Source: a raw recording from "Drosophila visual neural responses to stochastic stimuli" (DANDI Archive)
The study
The authors altered ion channel expression in single cell types of the fly's motion-detection circuit to ask how the timing of excitatory and inhibitory inputs relates to the speed tuning of motion detection. Tm3 is one of the excitatory inputs to the direction-selective T4 cells.

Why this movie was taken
It is one of many recordings of neural activity in control and manipulated flies during visual stimulation, and was not chosen for what it shows. This female fly carries RNAi against the calcium channel cacophony in Tm3. Tm3 axons in the optic lobe of the living fly express GCaMP6f (brighter when calcium rises), imaged by two-photon at 930 nm. One grey panel, fluorescence only. The clip covers 0 to 59.69 s in 195 frames, each averaging 4 raw frames (about 0.31 s, at the file's stated 13 Hz; its series header says 3 Hz, taken to be an error). It is the first 780 of 11577 raw frames. The stimulus during the clip and the scale are not recorded. Stored frames appear already motion-corrected; 53 raw frames with large shifts were moved back, so black margins and jumps may be artefacts. Stripes or uniform flicker are probably stray stimulus light. Contrast is fixed within this movie; bleaching is not corrected; the view may be rotated or mirrored.

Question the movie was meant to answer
Does calcium in Tm3 axons with cacophony RNAi change during a visual stimulus session, and if so when and where?

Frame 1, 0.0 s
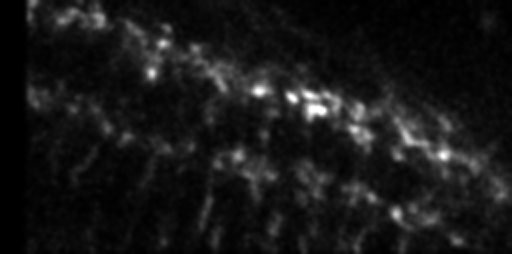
Tm3 cells are medulla neurons of the fly's visual system, each collecting L1 input from several neighbouring columns (PMC4496578), and one of the two largest, probably cholinergic, inputs that T4 cells use to compute the direction of moving bright edges (PMC5435463). The axon delivers this ON-pathway signal to T4 in layer M10 before continuing to lobula layer Lo4 (PMC4496578). At the terminals, depolarisation opens voltage-gated channels, with cacophony, the fly's only Cav2 gene, the main one for release at fly synapses studied (PMC11828482), and the entering calcium triggers transmitter release. RNAi should reduce cacophony here, so the recording asks how much calcium response remains, and when; other channels or incomplete knockdown could still supply calcium.

The Tm3 arbors form two roughly parallel layers, a stronger beaded one and a dimmer one, with thin neurites crossing beside the dimmer band, mostly on its far side. The beads are probably varicosities, and the thin processes probably axon shafts passing through or between the layers; I cannot assign layers with certainty, so the dimmer one may not be an output layer. A few varicosities in the brighter layer shine far above their neighbours, but one frame cannot separate high calcium from more GCaMP6f or denser arbor. This is therefore a starting level, not yet evidence of a response.

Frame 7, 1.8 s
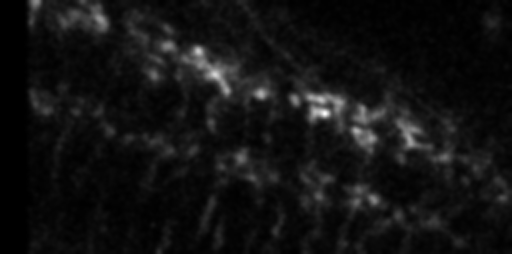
The Tm3 terminals show no calcium response I can separate from brain movement. In the brighter layer, a short rod-like neurite is strong at 0.6 to 0.9 s, fades by 1.5 s and returns at 1.8 s, while an isolated varicosity beside it does roughly the opposite, strongest at 0.0 and 1.2 s. GCaMP6f could follow calcium changes this fast, so neighbouring columns responding at different times remains possible. But the whole tissue jumps between positions over these two seconds, and different thin axon shafts become visible, so the brain is probably also moving in depth, carrying varicosities in and out of the imaging plane, which motion correction in the plane cannot undo.

By 1.8 s both layers are somewhat dimmer than at the start, including several of the brightest varicosities. That could be falling calcium, but a shift in depth fits as well. A convincing response would need to change intensity in structures that keep their shape.

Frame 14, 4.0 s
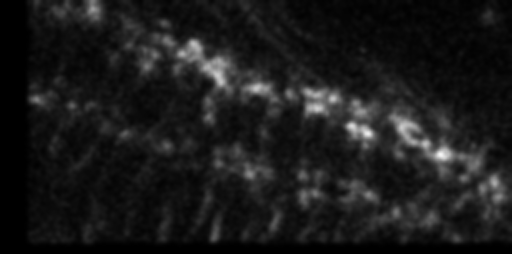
The Tm3 terminals give no calcium response I can separate from movement until the last frame, when stimulus light probably comes on. In the brighter layer, one terminal goes from a branched, Y-like outline at 1.8 s to an open loop by 3.4 to 4.0 s, and its neighbour from an irregular clump to two distinct varicosities. Arbors are unlikely to remodel within two seconds, so the imaging plane is probably cutting through different parts of the same boutons. At 2.5 s much of both layers dims and softens together, then sharpens by 3.4 s, which fits brain motion smeared within an averaged frame better than a shared fall in calcium. The tissue is displaced farthest at 3.1 to 3.7 s.

At 4.0 s the haze rises evenly across the field, outside the arbors as well, which probably marks stray stimulus light starting partway through that frame. The boutons at the end of the brighter layer beyond the loop gain signal in the same frame, and their bright neighbour gains almost half. This could be the start of an ON response, but the tissue also jumps back then, bringing that end of the layer into view, so one frame cannot decide it. Short beaded neurites reach from the brighter layer toward the dimmer one, as axons passing between them would.

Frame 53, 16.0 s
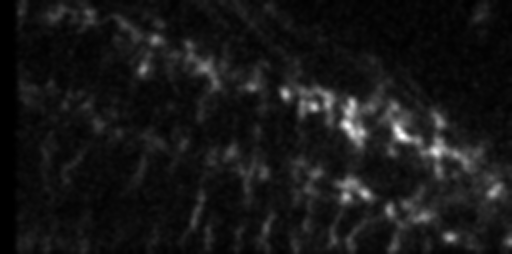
Tm3 terminals now answer light: three times, in both layers, boutons brighten together just after the field-wide haze steps up. The haze is on for about 2 s and off for about 2 s, from 4.0, 8.0 and 12.0 s, as stray light from a wide flash would be, and the boutons peak at 4.3, 8.3 and 12.3 s, all in the same 0.3 s step. In the later two cycles the boutons at the end beyond the cross-shaped terminal rise roughly fivefold above their dark level, far more than haze adds, while others gain less. This is what an ON pathway should do, so calcium entry survives the cacophony RNAi.

After the shared peak the terminals differ. Beyond the cross, signal falls to a plateau that lasts while the light is on and drops further after it goes off. In the clump on the other side it falls during the light and recovers in the dark, by 14.8 to 15.4 s, before the cross. That staggered recovery need not mean a pattern crossing the eye; recovery from suppression during the light is simpler. Motion in depth could contribute, because shafts change too and the tissue often shifts in the dark phase, but the recovery from 14.5 to 15.7 s occurs while the tissue hardly moves in the plane. At 16.0 s the haze is rising again and the cross is bright.

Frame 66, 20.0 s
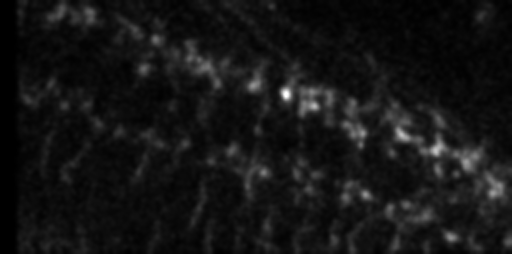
Tm3 boutons respond to a fourth flash at 16.3 s, all along both layers in one step, exactly 4 s after the last, then pass through the same light and dark phases. The cross, the boutons beyond it, the clump and the dimmer-layer boutons peak together as the haze comes on, which fits a wide ON stimulus driving many Tm3 cells at once despite the cacophony RNAi. By 16.6 s the clump has lost more of its peak than the cross, and most of both layers is weak by 17.2 s although the light is still on, as adaptation or inhibition after a transient ON response would produce.

The haze ends at about 18.1 s. At 17.8 s the cross still stands out and the isolated varicosity beyond the clump is nearly lost; by 18.5 to 18.8 s they have swapped, and the clump strengthens by 19.4 s. So some Tm3 terminals hold calcium during light while others regain it in the dark. This swap is less secure than the flash peak, because the tissue shifts between 18.2 and 18.8 s, axon shafts change, and a tilt in depth could favour one part of the layer. The cross recovers at 20.0 s, its shape still recognisable, as the haze begins to rise again.

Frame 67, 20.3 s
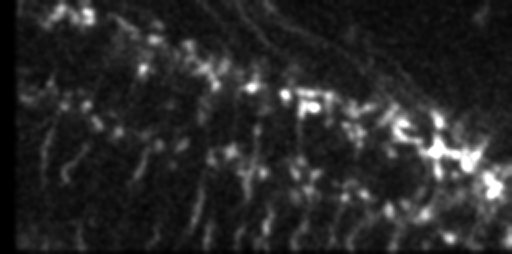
Tm3 terminals throughout both layers brighten together within one 0.3 s step, a calcium response to the light that has just come on. The haze began to rise at 20.0 s and is at full level at 20.3 s, as at the earlier flashes, so this is a fifth, synchronous ON response rather than a wave passing along the layer. The cross, the boutons beyond it and those at the opposite end of the layer all more than double while keeping their outlines, and the dimmer-layer boutons rise in the same step. GCaMP6f can rise this fast if presynaptic channels open together, so fast entry persists despite the cacophony RNAi.

The gains are unequal. The small group just before the hooked terminal adds only about half, and the isolated varicosity beyond the clump, already strong from the dark phase, barely changes. Terminals that recover in the dark have less room to rise, or receive different visual input. Axon shafts and thin neurites outside the layer also brighten; they could carry calcium themselves, though sharper focus may add something. The tissue hardly moves in the plane during this step, and the rise is locked to the light, which makes focus an unlikely main cause.

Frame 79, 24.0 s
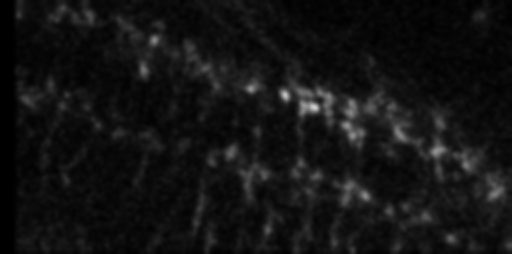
Tm3 terminals adapt during the light and then diverge in the dark, as after the earlier flashes. From the 20.3 s peak, signal falls steeply by 20.9 s while the light is still on, a decay plausible for GCaMP6f after a transient ON response. The boutons beyond the cross hold a plateau of about a third of their peak through 21.8 s, then fall once the haze ends at about 22 s. This suggests a sustained light response in these cells on top of the transient one.

The clump and the small group do the reverse: low during the light, they recover from 22.8 s in the dark and stand out at 23.1 to 23.4 s. The cross is nearly lost by 22.8 s and begins to return at 23.1 to 23.4 s, while the boutons beyond it stay low until 24.0 s, when the haze starts to rise again. Dimmer-layer boutons beneath the small group strengthen with it. The order therefore looks like different recovery after one shared flash, rather than proof of a travelling pattern. The tissue also shifts at about 22.8 to 23.1 s, so depth motion may exaggerate the dark recovery. Both kinds of response remain despite the cacophony RNAi.

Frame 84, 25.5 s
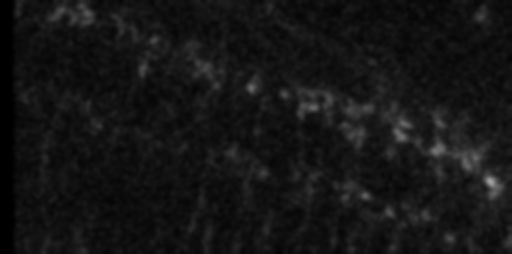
Tm3 boutons respond to a sixth flash, brightening abruptly in both layers at 24.3 s as the haze reaches full level, 4 s after the last peak. The cross and the boutons beyond it gain two- to threefold within 0.3 s while keeping their outlines, and so do those at the opposite end of the layer. The clump rises by over half and the small group by about a quarter; both were already recovering in the dark. Matching onset along the whole layer fits a wide light step reaching many Tm3 cells together, which would need fast calcium entry to survive the cacophony RNAi.

The signal is much weaker by 24.6 s and low in most boutons by 24.9 s, although the light stays on through 25.5 s. The fall therefore reflects a transient response that adapts or is inhibited, followed by calcium clearance, rather than the end of the flash. The farthest bouton again settles to a plateau while the isolated varicosity beyond the clump falls well below its level before the flash. The shafts rise and fade too, so axonal calcium probably changes with that in the terminals, and focus could still alter the amplitudes.

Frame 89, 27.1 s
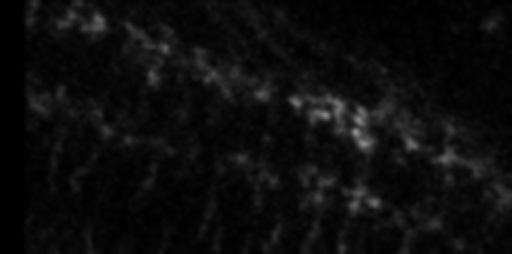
Tm3 terminals change state as the sixth flash ends: those that held calcium in the light lose it, and those suppressed in the light recover. The haze is on until about 25.8 s and gone by 26.5 s. The farthest bouton beyond the cross, still strong through 25.8 s, fades by 26.5 s. The small group before the hooked terminal gains from 26.5 s and the clump from 26.8 s, both standing out while the cross stays weak. The dimmer-layer boutons beneath the small group rise with it, and a faint process between them suggests that they share a Tm3 cell. These lower boutons weaken by 27.1 s while the upper ones hold.

The change at light-off suggests that the two sets of terminals differ in visual input or adaptation, and both retain calcium signals despite the cacophony RNAi. Movement limits the dark recovery, however: the tissue shifts by several micrograph features between 26.2 and 27.1 s, the hooked terminal loses its upper part and shafts sharpen. General refocusing cannot explain why the cross stays weak, but a tilt in depth could favour the clump and small group. The loss in the farthest bouton matches the end of the light more closely than the displacement.

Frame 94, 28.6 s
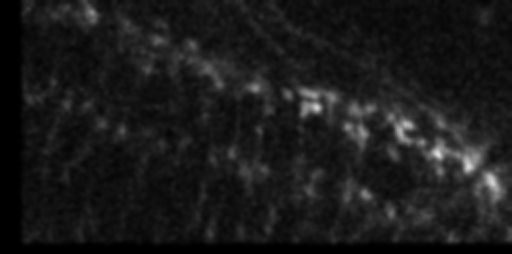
Tm3 boutons respond to a seventh flash at 28.3 s, together along both layers, after an uneven recovery in the dark. While the haze is still absent, the small group and hooked terminal strengthen from 27.4 to 27.7 s and the clump stays raised; the cross has begun to recover by 28.0 s, when the haze starts to rise. At 28.3 s the cross, the boutons beyond it, the opposite end and the dimmer layer all peak in the same step. So the final rise is not the last stage of a wave: a shared light response arrives on top of staggered dark levels. It again requires fast calcium entry despite the cacophony RNAi.

The cross and farthest boutons rise most, from low dark levels. The small group, already strong, gains only slightly and is weaker by 28.6 s, when most boutons have also dropped although the light remains on. That rapid fall fits a transient ON response with adaptation. Haze adds light too evenly, and far too little, to explain the cross's gain. Blur at 27.7 s and the tissue shift by 28.0 s limit how well I can time the dark recovery, but not the shared peak, whose timing follows the light.

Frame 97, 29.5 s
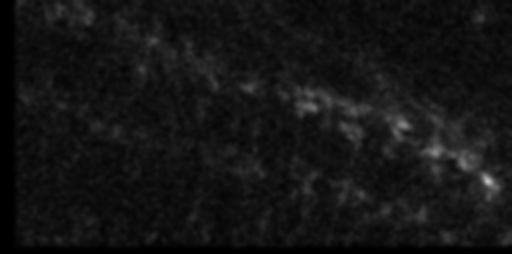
The Tm3 terminals adapt while the light is still on, with some terminals keeping a sustained response. The hooked terminal and the boutons just beyond the cross lose much of their signal by 28.9 s, and the clump, small group and dimmer-layer boutons fall well below their pre-flash levels by 29.5 s. Haze persists throughout, so this loss follows neither the end of the flash nor a fall in stray light. Adaptation or inhibition within the ON pathway could reduce calcium entry while pumps clear what has entered, over a time plausible for GCaMP6f.

The farthest bouton instead levels off at roughly twice its dark signal from 28.9 to 29.5 s, as it did during earlier flashes, and the cross stays moderately raised. These terminals probably receive more sustained drive or adapt less; slower clearance alone would give a continuing decay rather than a plateau. More GCaMP6f could make the bouton brighter but would not by itself give it a different time course. The shafts fade too, and the cross changes which arms it shows, so depth motion may add to the losses, though the tissue moves little in the plane. Sustained calcium entry can therefore also survive the cacophony RNAi.

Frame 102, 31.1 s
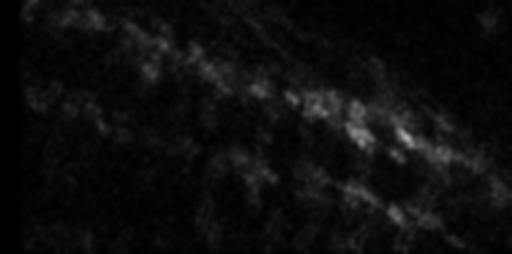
Tm3 boutons pass from light to dark again: the light-sustained terminals fall and the others begin to recover. The haze drops at about 30.2 s, ending the seventh flash. The farthest bouton beyond the cross, still raised at 29.8 s, loses signal at 30.2 to 30.5 s and is low by 30.8 s. The clump gains at 30.8 s, about 0.6 s after the haze drops, and by 31.1 s the small group, hooked terminal and cross are stronger as well. Calcium therefore seems to return to terminals that were suppressed during the light, despite the cacophony RNAi.

The dimmer layer changes in step in places: boutons beneath the clump rise at 30.8 s and weaken by 31.1 s, as those farther along strengthen. That could be matched drive to two arbors of the same Tm3 cells, but refocusing could do it too. Outlines soften at 30.5 s, shafts reappear at 30.8 s, the hooked terminal becomes a rod, and the tissue shifts to one side from 30.5 to 31.1 s, as it often does in the dark phase. The fall in the farthest bouton is therefore the firmer event, because it follows the light; the order of recovery is less certain.

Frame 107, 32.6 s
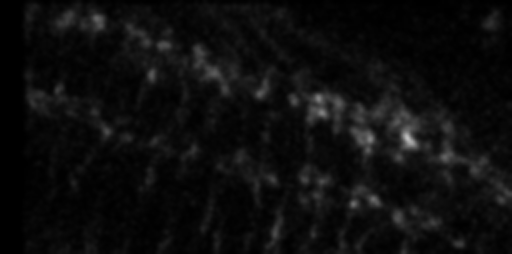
The Tm3 boutons lose their field-wide peak because the light does not return: no haze appears at 32.0 s, where the next flash would begin. The absence of the shared peak at about 32.3 s is a useful natural control. It shows that the earlier peaks needed the light and were not a rhythm of brain movement alone, and it supports reading them as ON responses that survive the cacophony RNAi.

Without the flash, weaker and uneven changes remain. The clump rises from 31.4 s to a maximum at 32.0 s, as does an isolated varicosity beyond it, while the small group and hooked terminal lose signal; by 32.6 s the clump is weaker and the hooked terminal strong again. In the dimmer layer, boutons under the clump are clearer at 31.7 to 32.0 s and those at the opposite end are raised from 31.4 to 32.3 s. These could be dark recovery, spontaneous activity or responses to a dimmer pattern that leaves no haze. The tissue is displaced throughout and shifts again at 32.3 and 32.6 s, while shafts sharpen and the hooked terminal's upper part reappears, so movement could account for much of the alternation. I would not infer a faster stimulus from it.

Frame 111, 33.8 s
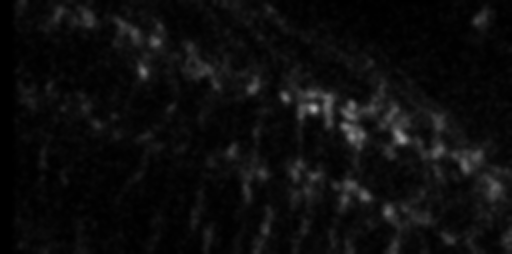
The Tm3 terminals show only small, uneven changes, with no light step and no shared peak. The hooked terminal, strongest at 32.6 s, loses signal by 32.9 s and stays below that level. The cross gains modestly by 33.2 s and weakens again by 33.8 s, and the boutons just beyond it are stronger from 33.2 s, while the farthest changes little. The clump fades through 33.2 to 33.5 s and then rises at 33.8 s. These changes are much smaller than the rises during the flashes, and without haze there is nothing to tie them to.

Local calcium changes remain possible, since the hooked terminal and cross weaken in the frame in which the clump gains, and one shared change of focus would not do both. They could be dark activity or responses to a dim pattern. But outlines soften at 32.9 and 33.2 s as the tissue moves back from its displaced position, and the isolated structure outside the layers sharpens along with the clump at 33.8 s, so a tilt in depth could explain much of the rest. I would not read a travelling order or a new stimulus rhythm from changes of this size.

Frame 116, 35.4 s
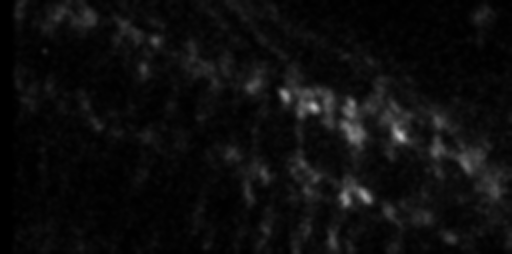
The Tm3 boutons keep changing modestly and unevenly in the absence of any light step. The clump is strongest at 34.2 to 34.5 s and then slowly loses signal, while the hooked terminal is weak at 34.2 s and climbs to its highest at 35.1 to 35.4 s. The boutons just beyond the cross dip at 34.5 s and peak briefly at 35.1 s, together with an isolated varicosity beyond the clump, too irregularly for an orderly progression along the layer. These could be local calcium changes during ongoing or weakly driven activity, with cacophony reduced, but they are far smaller than the flash responses.

In the dimmer layer, boutons beneath the clump fade after 34.5 s while the pair beneath the small group strengthens through 35.4 s. Shafts and outside neurites weaken in that last frame, so general refocusing cannot explain the pair's gain, and the tissue now moves little in the plane, which makes local calcium more plausible than in the last few seconds. But the small group above barely changes, so the two layers do not always share a phase, and the pair changes from an arch to two spots, so depth motion contributes.

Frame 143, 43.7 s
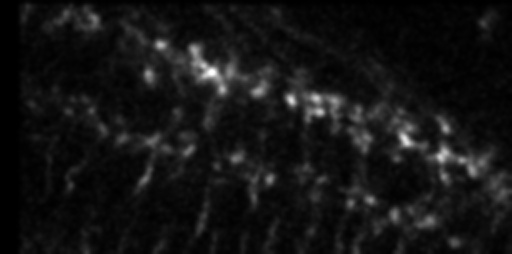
The Tm3 terminals give a strong local calcium response that travels along the brighter layer. The farthest bouton leads at 40.3 s, the boutons beyond the cross join by 40.6 s, and the cross fills from 40.9 to 41.2 s with all its arms recognisable. The hooked terminal next to it is weak until then but more than doubles by 41.5 s, as the others fade, and the clump gains a little at 41.8 s. An activation passing from neighbour to neighbour is very hard to explain by focus, so this is good evidence that calcium entry survives the cacophony RNAi. A moving local stimulus is a likely cause. No even field-wide haze accompanies it, unlike the flashes, so a full-field light step is unlikely.

Dimmer-layer boutons at the same end flare in the same order, and those at the opposite end of both layers brighten from 40.3 to 41.5 s, so a second region is active. Thin neurites leaving the brighter layer near the cross brighten and fade with it; they are probably axons of the responding cells carrying calcium. The signal drops severalfold by 41.8 s. After a low at 42.8 s, the hooked terminal recovers at 43.1 s and the cross follows to 43.7 s, when boutons midway toward the opposite end are also bright; sharper shafts mean focus contributes.

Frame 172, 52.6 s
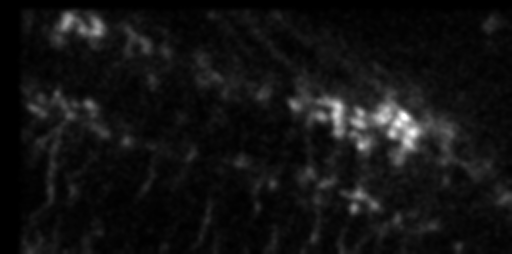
The Tm3 terminals produce two separate local calcium responses, the first beginning at the opposite end of the layer. Boutons there flare alone at 49.5 to 49.8 s, to several times their level, with dimmer-layer boutons below them; the terminals between them and the clump, and the clump itself, peak at 50.2 s. That order suggests drive passing along the layer, though the shafts also sharpen at 50.2 s and focus may add to the broad rise. Everything is low again by 51.7 s.

The second response starts nearer the cross. The clump peaks at 52.3 s, more than doubling in one step with its outline kept; the small group rises with it and peaks at 52.6 s, when the hooked terminal gains over threefold and the clump is already falling. The cross next to them stays weak. Extra boutons appear around the hooked terminal, as they did when it joined the response at 41.5 s, so they probably fill with calcium, although depth motion could add to their appearance. The opposite end brightens again, more weakly, while terminals between the two active regions stay weak, as a pattern with separated bright areas might produce. No even field-wide haze appears, so these look like local visual responses rather than another flash, with calcium entry persisting despite the cacophony RNAi.

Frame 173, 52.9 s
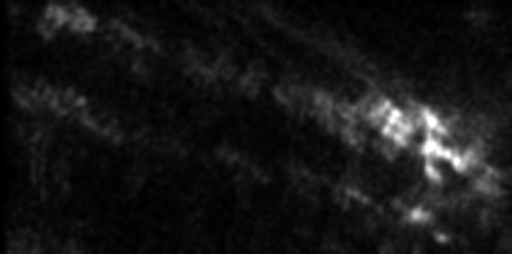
The Tm3 response moves on to the next terminals within one 0.3 s step: calcium probably floods the cross as activity leaves the clump and small group. The cross, faint at 52.6 s, becomes the brightest terminal with its arms filled and joined to the boutons beyond it, while the hooked terminal between the two regions rises a little further and the farthest bouton only begins to gain. Activity is therefore passing from the clump toward the farthest bouton, opposite to the order at 40.3 to 41.5 s, as a pattern moving the other way could produce.

The dimmer layer shifts the same way: boutons beneath the small group fade as a pair farther along, below the cross, lights up. That suggests that both arbors of neighbouring Tm3 cells receive calcium together despite the cacophony RNAi.

The falls are less secure. The tissue has jumped farther than at almost any other time, and shafts and most other boutons soften, so movement probably exaggerates losses that would be steep for GCaMP6f. A tilt favouring the cross's end could also help its gain, but a rise of over fivefold in a shape that stays recognisable needs more than focus.

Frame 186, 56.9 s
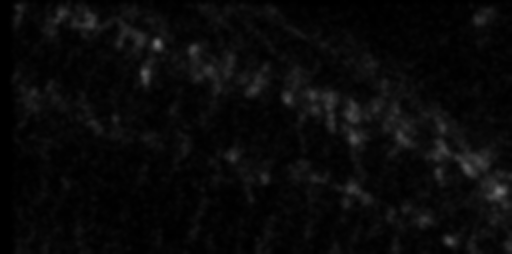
Tm3 terminals finish the sweep begun by the clump, with calcium reaching the last ones and then clearing. The farthest bouton, faint in the last frame, flares by 53.2 s and is the brightest in view at 53.5 s, while the cross is past its peak but still strong and the hooked terminal has fallen. From the clump's peak to the farthest bouton's, the sweep has taken about 1.2 s. The dimmer layer follows the same order: the nearer bouton of the pair below the cross peaks with, then weakens before, the farther one, so the two arbors again appear to share a phase. Focus is sharper by then, yet the clump and small group remain weak, so their fall was mostly real. The thin neurites leaving the layer near the cross brighten and fade with these terminals, as axons of the active cells would.

The cross drops severalfold by 54.2 s with its arms still distinct and deeper shafts visible, so this decay probably reflects calcium removal after entry stops. The farthest bouton again fades last. Boutons then stay low to 56.3 s, and the slight gain in the cross and isolated varicosity at 56.9 s is too small to call a response. A pause or weaker stimulus could explain the quiet; it shows that the strong responses, which survive the cacophony RNAi, are intermittent.

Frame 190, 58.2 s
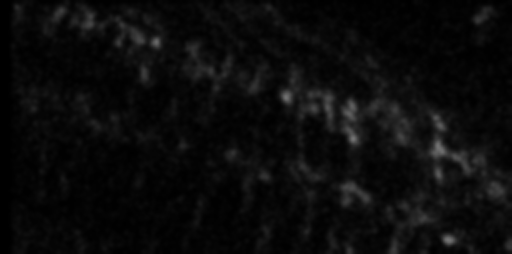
The Tm3 terminals stay essentially quiet, with small local gains that are too weak to call a response. The core and lower arm of the cross strengthen at 57.8 s and hold at 58.2 s with their shape preserved, while the farthest bouton, the brightest of that end at 56.9 s, becomes slightly weaker. At 58.2 s the small group and the arch-shaped pair beneath it in the dimmer layer gain a little as well. The cross reaches only about a quarter of its level in the strong sweep at 52.9 to 53.5 s, and the hooked terminal hardly changes, so no ordered sweep can be read from this.

Such changes could be low spontaneous calcium activity in single Tm3 cells, with cacophony reduced. Focus is as likely: outlines and some shafts sharpen at 58.2 s, just as the late gains appear, although the tissue moves little in the plane and the opposite end of the layer barely changes. The quiet also tells us something. With stable tissue and no light step, terminals stay low for more than three seconds, so the strong flares are not simply what movement or noise produces all the time in this recording.

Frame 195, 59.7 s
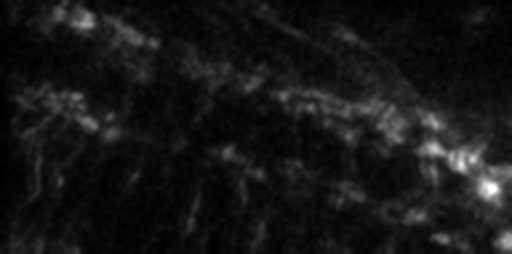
The Tm3 terminals end the clip with another strong, probably calcium-driven response. The cross's slight gain is gone by 58.5 to 58.8 s. At 59.1 s the cross, the boutons beyond it, the farthest bouton and the hooked terminal all roughly double or more in the same step with their outlines preserved, while the clump and small group gain by about half. At 59.4 s this end flares severalfold, strongest in the farthest bouton and progressively weaker toward the small group and clump. At this time resolution it is a graded local flare rather than an ordered sweep. Dimmer-layer boutons below the cross rise in the same two steps, so calcium probably enters both arbors despite the cacophony RNAi, and thin neurites leaving the layer brighten with them.

A little haze also appears across the field at 59.4 to 59.7 s, far less than during the flashes; it could be weak stray light or scattered fluorescence. By 59.7 s the cross and hooked terminal fall steeply, and the farthest bouton again holds longest. The opposite end gains as they fall, as a moving pattern might produce. However, the tissue has shifted by then: the clump has become a continuous band and different shafts appear, so depth motion probably contributes to the loss and to that late gain.

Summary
Tm3 cells carry light-increase signals through the medulla toward T4 (PMC5435463), and calcium entering their terminals drives transmitter release. With cacophony reduced by RNAi, the terminals still show strong, probably calcium-driven changes.

The first 4 s were dominated by brain movement. From 4.0 to 30 s an even haze, probably stray stimulus light, came on for 2 s and off for 2 s, seven times. After each onset boutons in both layers brightened in the same 0.3 s step, at 4.3, 8.3, 12.3 s and so on to 28.3 s, then fell while the light was still on. Boutons beyond the cross kept a plateau during light; the clump and its neighbours recovered in the dark. When the light did not return at 32 s, the shared peak was missing.

Weaker, irregular changes followed. Strong local responses came at 40.3 to 41.5 s (farthest bouton to hooked terminal), 49.5 to 50.2 s (opposite end first), 52.3 to 53.5 s (clump to farthest bouton) and 59.1 to 59.7 s (no clear order).

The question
Largely answered: calcium very probably changes in Tm3 axons despite cacophony RNAi. It rises throughout both layers at each of seven light onsets, up to about fivefold beyond the cross, and later in local sweeps along the brighter layer with outlines preserved.

The light timing comes from stray light; what was on the screen, especially after 30 s, is unrecorded. Depth motion distorts amplitudes, most in the dark phases, when the tissue often shifts, and the brightest boutons reach the display limit. Patchy, moving flares also occur in a control fly, but separately scaled clips under unknown stimuli cannot show what the RNAi changed.

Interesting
First, terminals share the onset but differ afterwards: the farthest boutons stay near twice their dark level for the rest of the flash, while the clump falls below its dark level and recovers after light-off, in all seven flashes. They could differ in visual input, inhibition or adaptation. Moderately sure; tilt in depth could contribute. Test with volumetric imaging, a calcium-independent red marker and known flashes.

Second, the plateau of the farthest bouton shrinks by about a quarter over seven flashes, yet strong flares return at 40.3 s. Adaptation is possible, as are depth drift and bleaching. Low confidence. Test by repeating identical flashes after varied rests, with and without RNAi.

Third, the later sweeps crossed the layer in about 1.2 s, in opposite directions at 40.3 and 52.3 s, with dimmer-layer boutons and thin neurites leaving the layer often rising together with the brighter boutons. Patterns moving in opposite directions could drive whole Tm3 axons. Moderately sure of the order, less of the cause; Tm3 processes do not map precisely onto single columns (PMC5435463). Test with sparse labelling of single Tm3 cells and bars moving in known directions.

